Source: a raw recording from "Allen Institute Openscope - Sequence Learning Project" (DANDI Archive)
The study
Head-fixed mice passively watch three 2 s greyscale natural movie clips (A, B, C) while a multi-plane two-photon microscope images four visual cortical areas at two depths each. It asks whether cortical neurons come to predict a learned sequence, and whether this is common to several areas.

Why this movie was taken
It is one of many recordings made before, during and after A-B-C training; nobody chose it for what it shows. Mouse 686385 (female, 168 days, Cux2-CreERT2;Camk2a-tTA;Ai93) had 4 earlier training sessions on record. Here clips and grey screen come in random order, back to back, 13 min into the session; recorded running speed is 0 throughout. Lateromedial visual cortex (LM), 175 µm deep. GCaMP6f in upper-layer excitatory neurons brightens when a cell fires. Left: fluorescence, fixed contrast. Right: the same field as dF/F against each pixel's median in this clip, black 0% to white +35%; decreases are not shown, dim pixels are damped and flickering speckle is noise. 161 frames over 59.58 s, 4 raw frames averaged into each, so fast events are blurred; 1.2 µm pixels, smoothed. Motion-corrected by the authors; bleaching not corrected.

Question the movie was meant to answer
Which cells, if any, change fluorescence, when, and is there any relation to the clips or grey screen?

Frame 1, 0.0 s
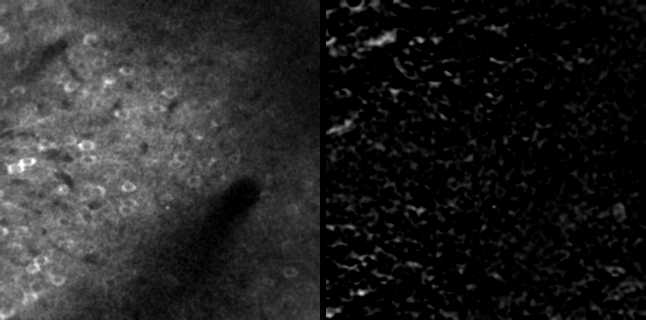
The field holds upper-layer excitatory neurons of LM, a higher visual area that receives strong input from V1. GCaMP6f fills the cytoplasm and stays largely out of the nucleus, so many somata appear as rings, set in a neuropil of dendrites and axons too fine to separate. Blood vessels contain no indicator and stay dark; the broad dark band is probably the shadow of a large vessel nearer the surface. When one of these neurons fires, calcium enters through voltage-gated channels and binds the indicator, which brightens within tens to hundreds of milliseconds and decays more slowly. In mouse V1, each natural image drives only a few percent of cells, but those cells do so repeatedly (PMC7018721). Randomly ordered clips and grey screen can test whether these LM neurons, after earlier training sessions, respond to particular clips.

At this moment a grey screen is showing, the second half of a period that began at -1.2 s, and the population is mostly quiet. Hardly any soma stands out in dF/F from the speckle; one faint rounded patch beyond the large shadow could be a weakly active cell. The brightest pair of somata shows no matching dF/F rise, so their brightness probably reflects high indicator content or resting calcium. The strongest elongated patches lie along dark vessels, which suggests slight tissue or vessel movement rather than spiking. Without a moving image, such quiet is expected of cells that need particular visual features.

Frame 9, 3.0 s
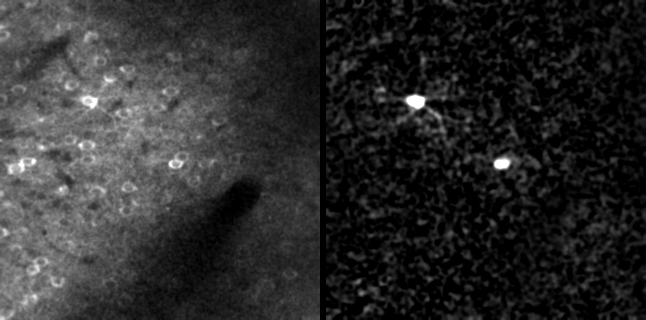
Two neurons have just fired, probably each a short burst of spikes, within about 0.2 s of clip A replacing the grey screen at 2.8 s. Both somata were at baseline at about 2.6 s and by 3.0 s stand 63% and 46% above it. The cell on the better-lit side of the field also brightens along thin processes leaving its soma. These are probably proximal dendrites, where back-propagating spikes open voltage-gated calcium channels. The second cell lies near the tip of the large shadow and touches a neighbour that stays dim, so this is single-cell firing rather than tissue movement. The timing suggests that the opening images of clip A drove both, but one presentation cannot separate that from coincidence.

During the preceding grey, a third neuron at the field edge beyond the shadow was bright at 0.4-1.1 s. It dipped at 0.7 s and rose again, so it probably fired at least twice before fading by 1.5 s; a weaker cell flashed at 2.2 s. Such firing needs no moving image. The patches along vessels vanished by 1.1 s, which supports movement as their cause.

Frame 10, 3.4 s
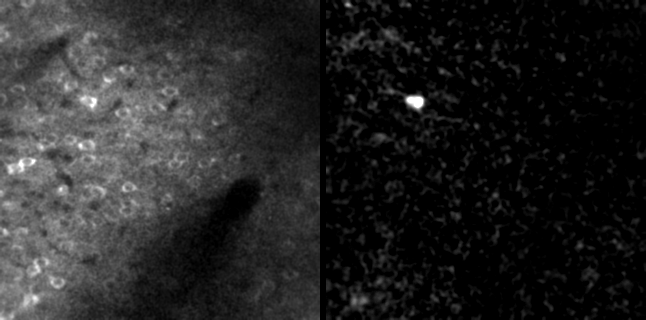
Clip A continues, and the two neurons that fired at its start have parted. The one on the better-lit side is still 48% above baseline, so its calcium remains high, either from continued spiking or because a larger burst is taking longer to clear. The cell near the shadow tip has fallen from 46% to about 2% while its dim ring remains. Calcium extrusion and unbinding from GCaMP6f, which is known to halve within roughly 0.15 s after a single spike, can account for that if the cell fired only briefly. The two neurons therefore probably respond to the same clip onset with bursts of different length.

The active cell's dendrites have mostly dropped out of view before its soma. Thin branches have more membrane per volume and can clear calcium faster. The surrounding rings and vessels keep their usual pattern, so a change of optical section is not needed to explain either loss. Diffuse dF/F patches have appeared near the vessel at the field edge, where no soma stands out; they could be active neuropil. No new soma clearly fires.

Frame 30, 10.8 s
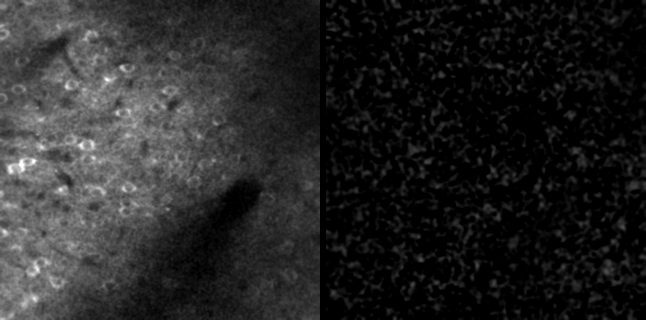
The population is quiet again as clip A begins (10.8 s), but each clip since the last note drew its own bout. As the first A ran on, another neuron near the shadow fired at 3.7-4.1 s, about 0.9 s after its onset.

Clip C then recruited two neurons in the dimmer tissue together: one just past the shadow's tip and one farther out rose at 5.2 s, 0.4 s after onset, and a third at the field edge beyond the shadow followed at 5.6 s. A cell in the better-lit tissue fired with them. When C returned at 8.8 s, the same three dim-tissue neurons fired again by 9.3 s. Repetition at the same delay makes drive by C's early images more likely than coincidence.

Clip B, between them (6.8 s), used other cells: one in the better-lit tissue and one at the far edge at 7.1 s, then another at 7.4 s. A weak rise spreads over most of the field during B and is still present at 8.2 s. It is largest in the well-labelled tissue and much smaller in the shadow, which favours neuropil activity, with scattered light reaching the shadow.

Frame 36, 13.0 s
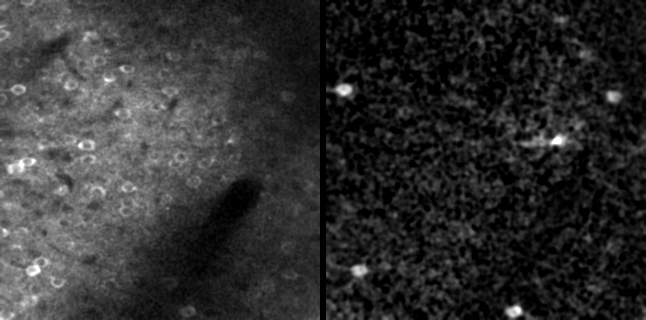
Clip C has just returned (12.8 s) and its neurons fire again. The cell just past the shadow's tip and the one farther out in the dim tissue, both active after the C onsets at 4.8 and 8.8 s, were at baseline at 12.7 s and are now 44% and 29% above it. Three other separated somata join them, two in the better-lit tissue and one at the field edge near the shadow's base, while close neighbours stay quiet. A third presentation with the same pair at the same delay makes an evoked response the best explanation. One soma carries a thin streak, probably a proximal dendrite filled with calcium. A weak diffuse rise accompanies them, larger in counts where labelled tissue is bright, as neuropil receiving shared visual input would give.

Before this, clip A (10.8 s) drew a different set. Two neighbours near the shadow tip rose modestly at 11.2 s and were gone by 11.5 s, when two cells in the better-lit tissue fired. The stronger stayed bright through 11.9 s and had nearly faded by 12.3 s, as expected for a brief burst. The dendrite-bearing neuron that answered the first A did not fire this time, so its response is not guaranteed.

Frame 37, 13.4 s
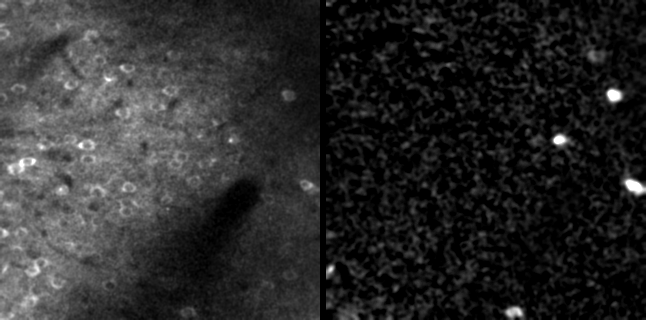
Clip C is about half a second old, and its neurons now show different delays and durations. Beyond the shadow's tip, the outer dim-tissue soma has climbed from 29% to 63% above baseline, so it probably kept spiking. The field-edge neuron, at baseline a moment ago, has jumped to 52%; it also lagged the other two by one sample after the C onset at 4.8 s. A consistent lag would suit a cell that prefers slightly later images in the clip, or a longer synaptic route. The cell at the field edge near the shadow's base stays raised but slightly weaker.

The two cells in the better-lit tissue are back in the speckle. They took no part in the earlier C bouts, so they may have fired incidentally or answer C unreliably. A smaller patch has also appeared at the opposite edge, perhaps a cell cut off by the field.

The neuron with the streak remains bright at 55%, but the streak and the diffuse rise are gone, as expected if thin processes clear calcium faster than the soma.

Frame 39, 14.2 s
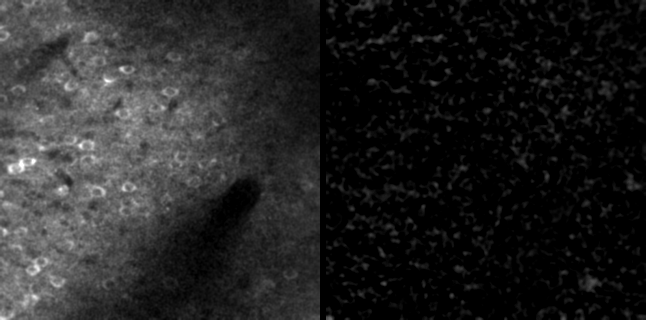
The C-responsive neurons have now stopped firing or nearly so, although clip C still has about 0.7 s to run. Their drive therefore came from its opening images rather than from the clip as a whole. They switched off in a staggered way: the field-edge cells near the shadow's base and at the opposite edge were within the speckle by 13.8 s, while the two outer somata beyond the shadow were weaker but still raised and had faded by 14.2 s. Both of those somata are also now hard to find in raw fluorescence, so calcium made them visible.

GCaMP6f signals are known to halve in roughly 0.15 s after a single spike in vivo, more slowly after bursts, so falls over one or two samples fit brief firing that has ended.

At 13.8 s, 1.0 s into the clip, a thin, nearly straight process also lit up at the field edge, without an active soma in view. It is probably a dendrite, or possibly an axon, of a neuron outside this section; a fainter trace at the same place accompanied C at 5.6 s, so its parent may prefer later images of the clip.

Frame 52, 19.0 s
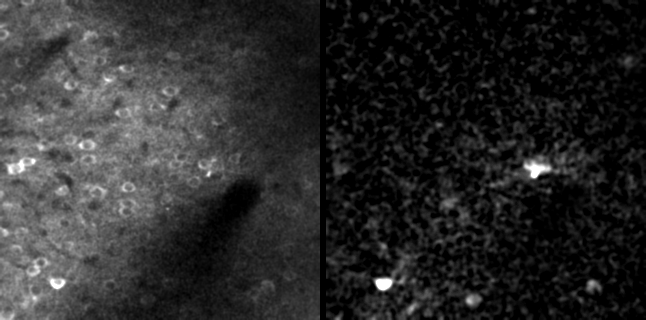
Two more C presentations recalled the same neurons, and clip B has just replaced them with others. After the C onset at 14.9 s, the cell past the shadow's tip and the outer dim-tissue cell fired at 15.3 s; after the next, at 16.9 s, they fired again at 17.1 s. The field-edge neuron was weak at 14.9-15.6 s and strong at 17.5 s, lagging once more, and the cell near the shadow's base rose both times. The thin process at the far edge also reappeared at 15.6 and 17.9 s. These are the fourth and fifth C presentations without a failure in the main pair, and three in a row did not abolish the response. This is a repeatable, stimulus-locked group rather than a constantly changing set.

Another soma deeper beyond the shadow switched on at 17.1 s and stays weakly raised at 19.0 s, so it probably kept spiking.

Clip B began at 18.9 s. One soma in the better-lit tissue, already a dim ring, is now 50% above baseline, its cytoplasm bright around a dark nucleus. An irregular cluster near the shadow tip, probably touching somata or one soma with dendrites, is also strong, but part of it was active at 18.6 s, before B, so B cannot have started it.

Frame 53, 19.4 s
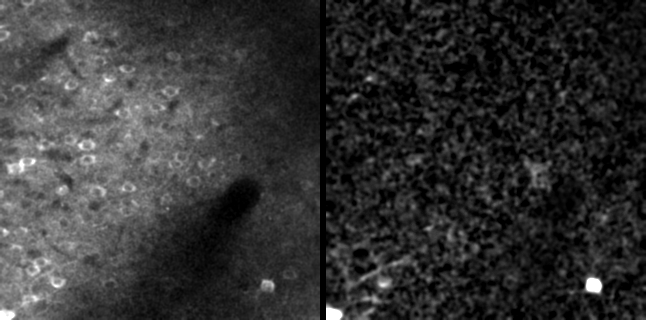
About 0.5 s into clip B, activity is broader than at any earlier moment. The soma beyond the shadow that was weakly raised at 19.0 s has jumped from 15% to 91% above baseline, so it fired a further, stronger burst. A neuron cut by the field edge in the better-lit tissue also rises past the dF/F ceiling. Both were already visible as dim cells, which favours calcium entry over movement into focus. At the same time the background between somata brightens by nearly 5%, as it did more weakly during the previous B. The gain is much larger in well-labelled tissue than in the shadow, so it is probably neuropil: many dendrites and axons receiving or carrying the same visual signal.

The two strong sites from 19.0 s have nearly switched off. The ring-shaped soma keeps a residue of about 27%, as expected while GCaMP6f decays after a brief burst, and the cluster near the shadow tip leaves only a diffuse patch.

A thin, straight process has lit up near the fading soma, probably a calcium-filled dendrite, but its parent cell cannot be traced. With B seen only twice so far, these cells cannot yet be called B-selective.

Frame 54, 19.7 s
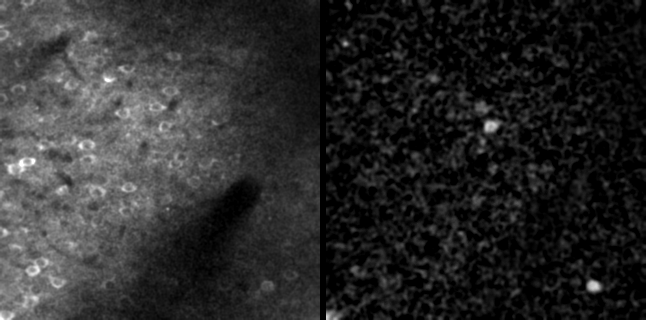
The pair that answered the early part of clip B is winding down while a different cell lights up in the better-lit tissue, so firing moves between neurons as the clip's content changes. The soma beyond the shadow has dropped from 91% to 29%, and the edge-cut neuron keeps only a remnant. Both falls fit calcium clearance after firing has slowed or stopped. The ring-shaped soma fading since 19.0 s is now near baseline but still visible as a dim ring, so its dF/F loss is calcium decay rather than loss of focus. The diffuse rise is also subsiding.

The newly raised soma had no distinct ring at 19.4 s and now shows one. The surrounding tissue keeps its usual pattern, so spiking best explains this; a ring just beside it rises weakly too. The thin process vanished completely, as fast dendritic calcium clearance would allow. The cell fires about 0.8 s after B began, later than the pair before it, which suggests preference for a later part of the clip. One presentation cannot confirm that.

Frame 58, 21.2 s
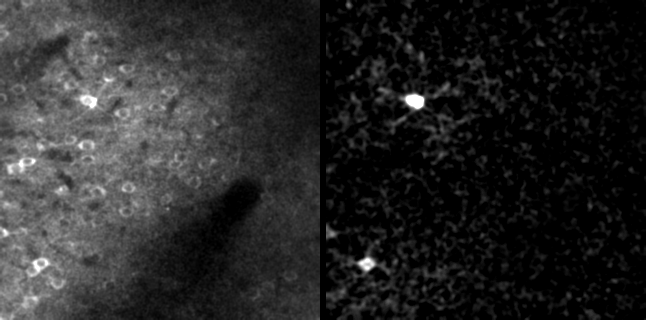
The neuron that fired at the first clip A has fired again, about 0.3 s after A returned at 20.9 s. Its soma in the better-lit tissue was at baseline at 20.9 s and is now 68% above it, most likely a burst, while several thin processes radiate from it as they did at 3.0 s. Because they leave in different directions, these look like proximal dendrites filled with calcium by back-propagating spikes, rather than movement smear. It has been silent through every B, C and grey period since, although it also missed the A at 10.8 s. Drive by A's opening images is therefore likely, but not fully reliable.

A second neuron, much farther toward the shadow's base, rose within the same 0.4 s. Its indicator brightens around a dark nucleus, but the touching soma shows no matching rise, which favours single-cell firing. It did not respond to the earlier A clips.

Earlier, late in clip B, the cells active at 19.7 s faded to baseline or nearly so by 20.1 s. A different elongated soma then appeared at 20.5 s, alongside a field-edge patch, and was gone by 20.9 s, consistent with brief firing.

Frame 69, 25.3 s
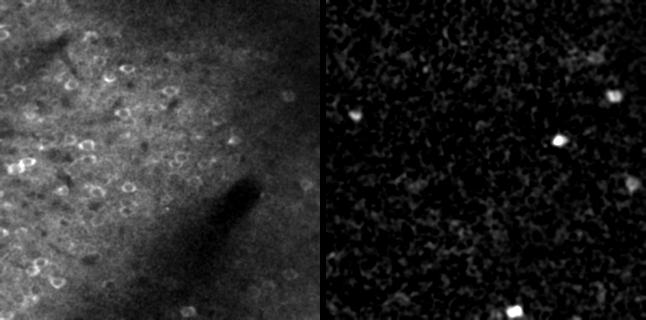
The C group has fired again, 0.4 s after clip C followed a grey screen. Grey ran from 22.9 to 24.9 s and held the population almost silent, with only small, brief spots that may be dendrite segments. Then the cell past the shadow's tip, the outer dim-tissue cell and, more weakly, the field-edge cell rose together, with the neuron near the shadow's base already up at 24.9 s and the strongest it has been. A fifth cell, in the better-lit tissue, had risen weakly at the C onset of 8.8 s too. This is the sixth C in a row to recruit the main pair, whether C followed A, B, C or grey, so the response follows the clip itself rather than its place in a sequence. Somata in the dim tissue became visible in raw fluorescence while other rings kept their sharpness, so calcium entry explains this.

The two neurons from 21.2 s ended differently. The A-responsive one had fallen to 12% by 21.6 s and baseline by 22.0 s. The other rose further, from 33% to 62% at 21.6 s, so it kept spiking after its neighbour stopped, and was near baseline by 22.3 s.

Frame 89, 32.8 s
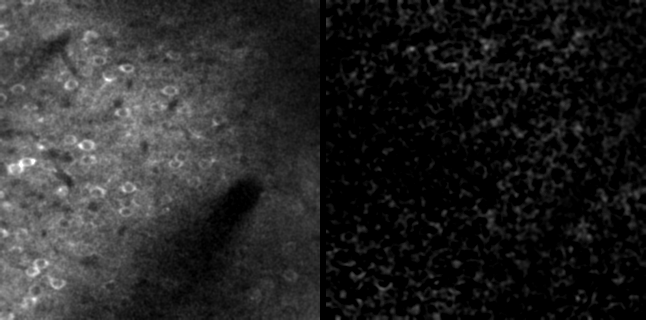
The population has fallen quiet just as clip B starts, after a grey period and two A clips. All five cells from 25.3 s were at baseline by 26.4 s. Soon after grey replaced C at 26.9 s, however, the C neuron past the shadow's tip fired again, 41% up at 27.2 s, with a faint rise in the field-edge C cell. This could be a response to the clip ending, or a spontaneous burst. The weaker C-associated cell in the better-lit tissue fired through the same grey, peaking at 27.9 s.

The A-responsive neuron with bright dendrites then answered both A clips, at 29.0 s and far more strongly at 31.3 s, when it reached 66% with its processes visible. It had largely faded by 31.7 s, so it fired a second full burst rather than a weak return. Within the first A, firing passed in order to a second cell at 29.4 s, then to a neuron near the shadow at 29.8-30.2 s, which had also fired 0.9 s into the first A. Another soma was active at 30.2 s. Different neurons thus seem to follow different moments of one clip.

Now only a faint patchy rise remains toward the dimmer side, without active somata and close to noise.

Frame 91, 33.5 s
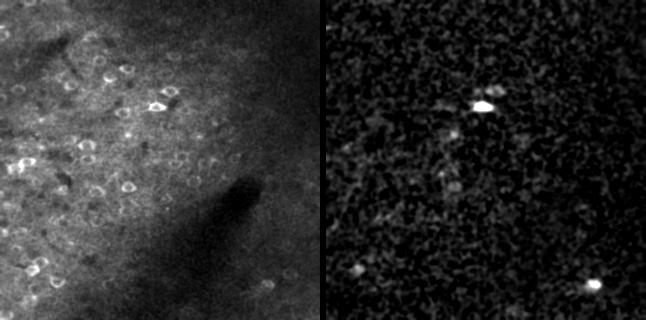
Firing has resumed with clip B (onset 32.9 s), passing between neurons within its first 0.6 s. A compact site in the better-lit tissue fired first: it rose 41% at 33.1 s, with a thin process running obliquely from it, and has fallen to 23% now. It is probably a small section of a soma with a calcium-filled dendrite, and the process clearing before the site fits faster calcium removal in a thin branch. A cell cut by the field edge was also bright at 33.1 s.

As they faded, two widely separated somata rose past the dF/F ceiling: one in the better-lit tissue, already present as a dim ring, and one beyond the shadow. The latter also fired its strongest burst 0.5 s into the previous B, so B probably drives it, although it has once fired during C. The ring beside the first was already weakly raised at 33.1 s, so its signal is not simply spillover from the brighter cell.

Weaker rises appear in a few other rings, and the background brightens again, as in both earlier B clips. The tissue structure is unchanged, so widespread weak drive by B explains this better than movement.

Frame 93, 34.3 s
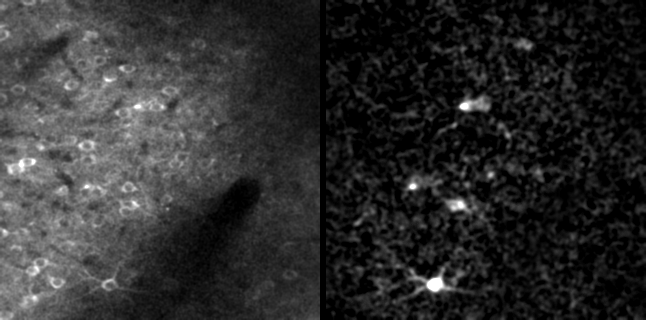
A neuron near the base of the shadow has just fired strongly, probably a burst, late in clip B, about 1.4 s after its onset. It was at baseline at 33.9 s and is now 51% above it, with its nucleus dark and at least five thin processes radiating from the soma. They are probably basal dendrites, which in upper-layer pyramidal cells spread roughly within the imaging plane, filled with calcium by back-propagating spikes. Nearby somata gain no such processes and the tissue keeps its usual pattern, so a focus shift does not explain this. The cell did not fire in the two earlier B clips, so B alone does not ensure its response.

The earlier pair has separated. The soma beyond the shadow was nearly at baseline by 33.9 s, while the one in the better-lit tissue rose further then, to 85%, and is now down to 19%. A compact bright spot has appeared beside it, perhaps another cell or a dendrite.

Two adjacent sites in the better-lit tissue rose modestly at 33.9 s and are gone, replaced by smaller sites nearby. B thus keeps recruiting small, changing sets of cells well past its onset.

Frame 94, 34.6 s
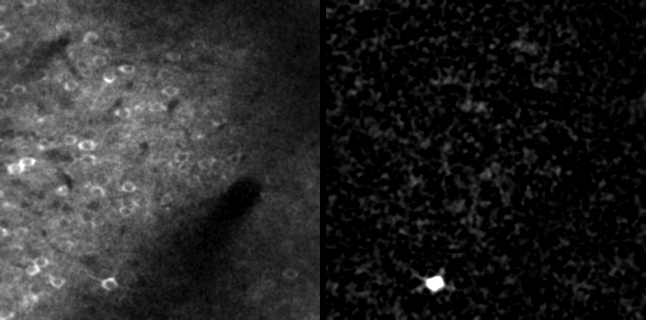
At the end of clip B, the neuron near the base of the shadow is almost the only active cell. Its soma is still 50% above baseline, as high as a moment ago. A very brief burst early in the previous sample should have decayed by half or more, so the neuron probably kept spiking, or fired a sizeable burst late in that sample; the averaging over 0.4 s cannot separate these. Its dendrites have mostly dropped out, leaving one short stub and a faint process. Thin branches have more membrane per volume and clear calcium faster than the soma, and the rest of the tissue shows no sign of a changed optical section.

In the better-lit tissue, the compact spots and thin processes seen at 34.3 s vanished together, leaving only weak patches at the earlier soma, now 12% up, and a neighbour. Their joint loss fits B's drive ending for these cells, with fast clearance from small compartments. Whether the compact spots were separate neurons or dendrites remains open.

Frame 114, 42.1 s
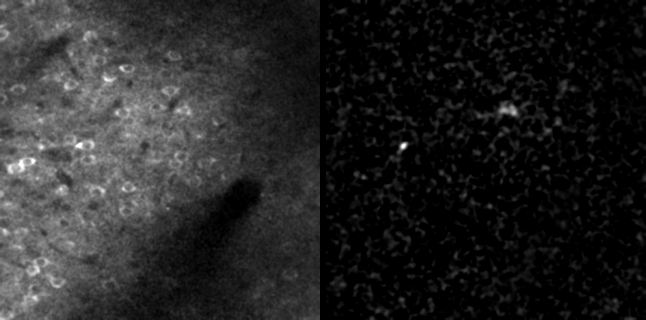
Between quiet grey stretches, clips A and C each called up neurons seen before. The strong neuron near the shadow's base was back at baseline by 35.7 s, its raw ring nearly lost, so high calcium had made it conspicuous. In clip A (34.9 s), a cluster near the shadow tip fired at 35.4 s and a soma in the better-lit tissue at 35.7 s; the latter also fired 0.5-0.8 s into two earlier A clips. The dendrite-bearing A neuron stayed silent, its second failure. Grey followed, with single cells at 36.9 and 37.2 s and near silence by 38.4 s.

Clip C (38.9 s) then recruited its dim-tissue pair at 39.1 s and the field-edge cell at 39.5 s, late as before. The neuron near the shadow's base fired again at 40.2 s, 1.3 s into C, so it is not exclusive to B.

The field-edge C cell was at baseline by 40.6 s but rose again at 41.0 s, just as grey replaced C, with a weaker return in the cell past the shadow's tip. A similar return followed the previous C-to-grey change, hinting at a response to clip offset. Now, in grey, an irregular cluster is moderately raised and a compact spot brightens one side of an already bright ring.

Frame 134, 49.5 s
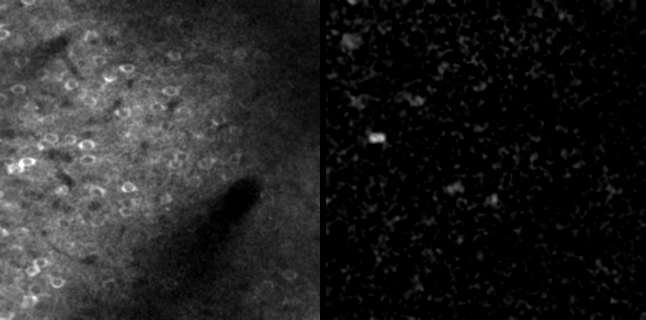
Each clip again drew its own neurons, one or two at a time. The cluster and compact spot from 42.1 s were gone by the time C began at 42.9 s. At 43.2 s the C pair in the dim tissue fired for the eighth C in a row, joined by the field-edge cell at 43.6 s, one sample late as usual, while the thin process at the far edge showed faintly at 43.9 s. All had ended by 44.7 s.

Clip A (44.9 s) then drove the dendrite-bearing A neuron at 45.1 s. A cell near the field edge in the better-lit tissue followed at 45.8 s and was back at baseline by 46.9 s. Grey (46.9-48.9 s) brought near silence apart from one modest cell at 47.7 s and a speck at 48.4 s, much as in the earlier silent grey period.

When A returned at 48.9 s, the same A neuron fired at 49.2 s. Now it has nearly faded and a ring-shaped neuron in the better-lit tissue is 23% up, the same cell that fired 0.5-0.8 s into three earlier A clips. The order repeats that of 29.0-29.4 s, early cell then later cell, as if A's successive images drive them in turn. Weaker patches elsewhere are doubtful.

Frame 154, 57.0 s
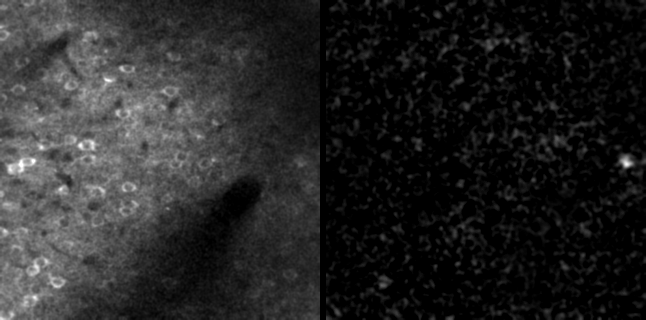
One neuron beyond the shadow is clearly active but already fading as clip C begins (56.9 s). It was at baseline at 56.2 s and brightest at 56.6 s, 43% up, so it fired late in clip A and C did not trigger it.

After 49.5 s the A clip ran on: the cell near the better-lit field edge fired at 49.9 s, 1.0 s into A, matching its delay in the previous A. Clip B (50.9 s) drew a neuron cut by the field edge at 51.4 s, with another near the shadow's base, and a diffuse rise; B again (52.9 s) re-excited the edge-cut cell at 53.2 s. Another cell, cut by the edge near the shadow's base, was bright at 52.1-52.5 s and again at 54.4 s, 1.2-1.5 s into each B. It had also risen 1.4-1.6 s into two earlier B clips, so it probably prefers late images of B.

At 53.2 s streaks across the tissue show brief movement, so only compact, soma-sized rises then are likely firing. Clip A (54.9 s) again drove the dendrite-bearing A neuron at 55.1 s, together with a cluster near the shadow tip. Near-silence from 55.9 s fell late in A, not in grey.

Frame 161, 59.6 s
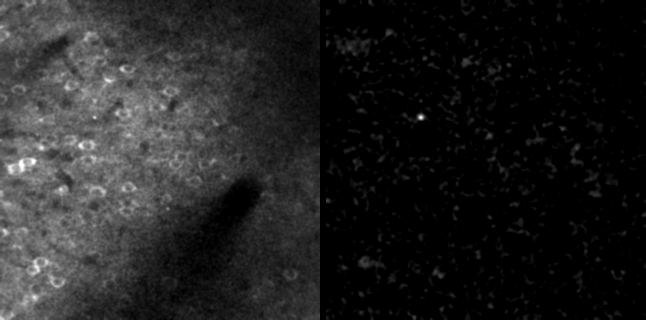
The minute ends with one more response to C and one more to A. The cell active at 57.0 s was already fading at 57.3 s, 0.4 s into clip C, when the C pair in the dim tissue rose together, one of them 69% up. With this the pair has answered all nine C presentations. The weaker was gone by 57.7 s and the stronger by 58.1 s, and the thin process at the far edge lit at 57.7 s, late in the sequence as before. A two-lobed site in the better-lit tissue then fired strongly, probably one soma or two touching ones, and the field was silent by 58.8 s.

Clip A began at 58.9 s, and at 59.2 s the dendrite-bearing A neuron fired, its eighth response in ten A presentations. Now its soma is back at baseline while a speck about 20 µm away, faint at 59.2 s, is bright. If it were a dendrite of that cell it should clear faster, so a process of another neuron is more likely. The diffuse patch along the vessel has brightened in several A clips about half a second after onset, so it is probably neuropil driven by A rather than movement.

Across the minute, firing was sparse, but part of it was clearly tied to the identity of the clip.

